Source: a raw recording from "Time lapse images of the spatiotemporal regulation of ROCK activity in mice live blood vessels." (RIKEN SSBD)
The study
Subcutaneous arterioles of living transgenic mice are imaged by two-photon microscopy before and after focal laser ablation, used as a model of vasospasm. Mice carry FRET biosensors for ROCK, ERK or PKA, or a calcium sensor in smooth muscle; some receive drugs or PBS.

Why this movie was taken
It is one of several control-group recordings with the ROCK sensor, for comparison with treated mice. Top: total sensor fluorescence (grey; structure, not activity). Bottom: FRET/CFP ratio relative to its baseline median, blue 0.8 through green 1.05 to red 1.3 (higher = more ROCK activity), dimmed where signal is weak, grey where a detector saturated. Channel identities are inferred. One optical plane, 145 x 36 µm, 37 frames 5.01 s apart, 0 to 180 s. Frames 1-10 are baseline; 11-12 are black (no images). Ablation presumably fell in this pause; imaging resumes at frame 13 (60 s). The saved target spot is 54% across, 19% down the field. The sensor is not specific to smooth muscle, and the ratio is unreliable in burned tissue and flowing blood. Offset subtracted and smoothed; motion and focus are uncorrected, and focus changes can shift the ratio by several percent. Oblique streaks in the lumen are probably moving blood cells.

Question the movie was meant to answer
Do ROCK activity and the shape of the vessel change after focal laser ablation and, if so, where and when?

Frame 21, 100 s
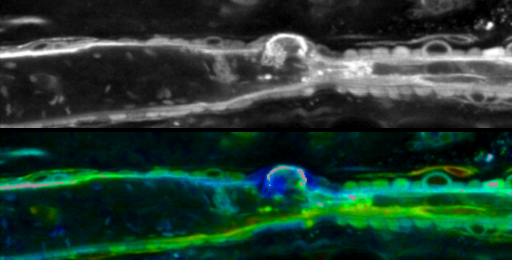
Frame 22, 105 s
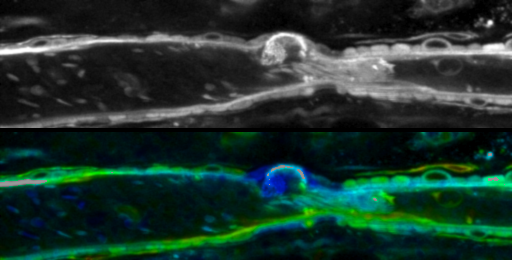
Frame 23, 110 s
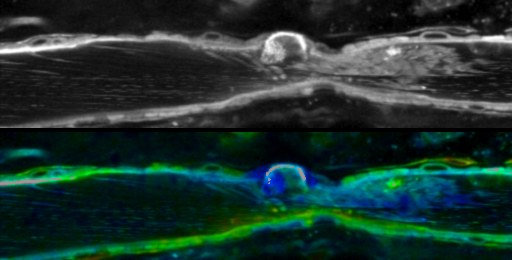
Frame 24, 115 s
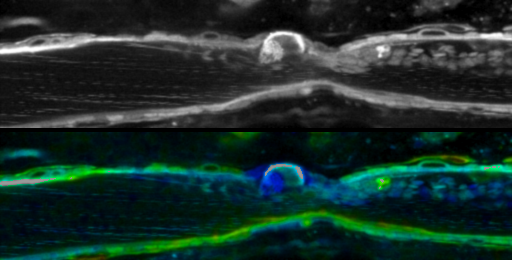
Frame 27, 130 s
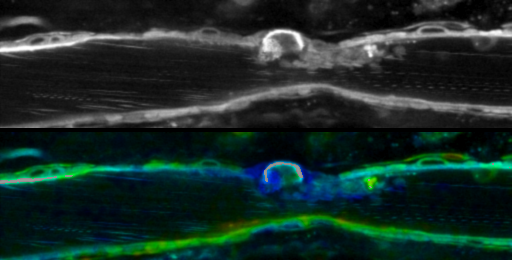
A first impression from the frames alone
Thrombus grows beyond the downstream rim of the burn, facing the crest of the opposite wall, while part of the burned cavity stays empty. Seen: from about 100 s the downstream half of the burned chamber is dark. The granular mass sits beyond its downstream lip, roughly 10-25 µm past the centre of the burn. The 155 s lobe projects toward the crest of the opposite wall, where the channel is narrowest, and the 175-180 s regrowth is in the same zone. Established: platelets can aggregate in decelerating flow just past a narrowing, as well as on exposed matrix. Inference: the muscle-made protrusion may help place the thrombus by setting a local shear gradient. The spasm would then shape the clot as well as coexist with it. Heat-fixed tissue in the burn may also be a poor platelet substrate compared with its living edge.

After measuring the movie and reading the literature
Clot sits just downstream of laser burn
In one mouse arteriole the clot keeps regrowing just past the downstream edge of a laser burn, where bright debris was already lying while the vessel was clamped shut; none of three usable comparison recordings shows the same placement, and the cause is untested.

The tests that would settle the cause (labelled platelets, flow velocity, a z-stack, the same burn without spasm) cannot be run on these data. What follows rests on one vessel.

The arteriole clamps shut after the burn, reopens from about 100 s, and carries a granular, probably platelet-rich, mass. The reader noticed that it sits past the burn, opposite a bulging wall. The offset is real: in 10 of 10 frames from 130 s, leaving out one in which a piece detaches, the mass is centred 17-20 um beyond the burn centre, or about 12 um if material under the burn is counted. Burn drift is at most 3 px. The large lobe comes nearest the opposite wall 3.5-6 um past its crest. Two parts need correction. The dark half of the cavity held bright clumps until reopening and afterwards stays brighter than flowing blood, perhaps through glare, so it is not shown to be empty. And the opposite wall already arched at baseline; the added shift is only 5.2 falling to 2.5 um.

What places the clot? Between 80 and 95 s, with the downstream lumen almost unchanged from frame to frame, bright debris already reaches 22-23 um past the burn centre in 4 of 4 frames. On reopening it moves right, and a bright clump remains at 23-26 um for 11 of 11 frames. The later mass lies between the burn lip and this clump. I infer that debris lodged there and that the clot then grew along the flow. Against this, the clump's ratio colour differs from both the burned cavity and the mass, so it may be neither burn material nor the seed, and I put the explanation at only 50%.

The reader's shear-gradient idea is well precedented: platelets aggregate beyond narrowings in microchannels and in stenosed mouse carotids. It may help regrowth, but clot area does not follow crest height (a weak test). By eye, 0 of 3 informative movies shows the same placement: one mass lies over the scar upstream of the throat, one throat has no sizeable clot, and in one reopened vessel the clumps stay around the burn. Automatic centroids in two of these lean slightly downstream but include wall.

The source paper could not be found and its record is silent. A clot trailing downstream is an expected form under strong flow. What remains new is one vessel's sequence, without proof of cause.

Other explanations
(1) Shear gradient of the spastic throat as the main cause; about 20%. For: the mass lies at and just past the throat; post-stenotic aggregation is established. Against: the crest is partly pre-existing; debris was there before reopening; a throat in PBS_02 carries no sizeable thrombus; in 191212_5b the mass is upstream of the throat. Area does not follow crest height (Spearman 0.02, p=0.94, 13 frames), a weak test because crest height only declines. The decisive test, removing the protrusion, was not available.
(2) Ordinary flow-swept thrombus rooted on the burn lip, with neither debris anchor nor opposite wall needed; about 25%. For: trailing shape, detaching end, models; hue mismatch between anchor clump and mass.
(3) Plug centred on the burn above or below the plane; about 5% as the whole account, untestable here.
Heat-fixed tissue as a poor platelet substrate: untested. The packed upstream half and the mass over the scar in 191212_5b argue against a general rule.

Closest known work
Nearest: PMC6763557 (review, opened in part), which reports the work of Nesbitt 2009 and Westein: constriction creates shear gradients and platelets aggregate past the stenosis, in vitro and in damaged, stenosed mouse carotids. Same: aggregate at and past a narrowing. Differs: imposed stenosis and larger vessel, no burn, no self-generated spasm. Left as new: only the sequence in which debris lies downstream during a spasm and the clot later occupies that stretch, in one vessel.
PMC3806794 (opened in part): micro-contraction, aggregates in the downstream expansion; only streamlines on the contraction side contribute, which argues against an opposite-wall cause. In vitro.
PMC4627739 (opened in part): arteriole model, torch-like thrombus growing along the flow when convection is strong. No spasm.
PMC10771506 (opened in part): imaging and flow modelling of laser-injury clots in mouse cremaster arterioles; passages read do not treat spasm or offset.
The original Nesbitt and Westein papers were not opened.

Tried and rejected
First segmentation included the lower wall; its tip and gap values are discarded. A check excludes 10 px above that wall, so gaps are clipped at 2.0 um. Wall tracing failed at frames 21-22. Area against crest height: no relation. A punctate-edge measure of the debris front hit the end of its window and is discarded; the bright-edge measure also hits its window before frame 16 and is used only from frame 17. Claim withdrawn: the anchor clump came from the burn (hue mismatch). Automatic centroids in 191212_5b and 200115_5c take in wall and are not relied on, though they point slightly the other way. Processing: smoothing, gamma and fixed contrast cannot shift a centroid by 9-20 um, and burn drift is at most 3 px in frames 25-37. No averaging is involved. But the single plane could hide the true attachment, the dark cavity may be affected by glare, 5 s sampling limits identity, and the recording ends at 180 s with the mass still present. Two dataset movies (190209_1a, PBS_03) stayed unopened because of the five-movie limit.

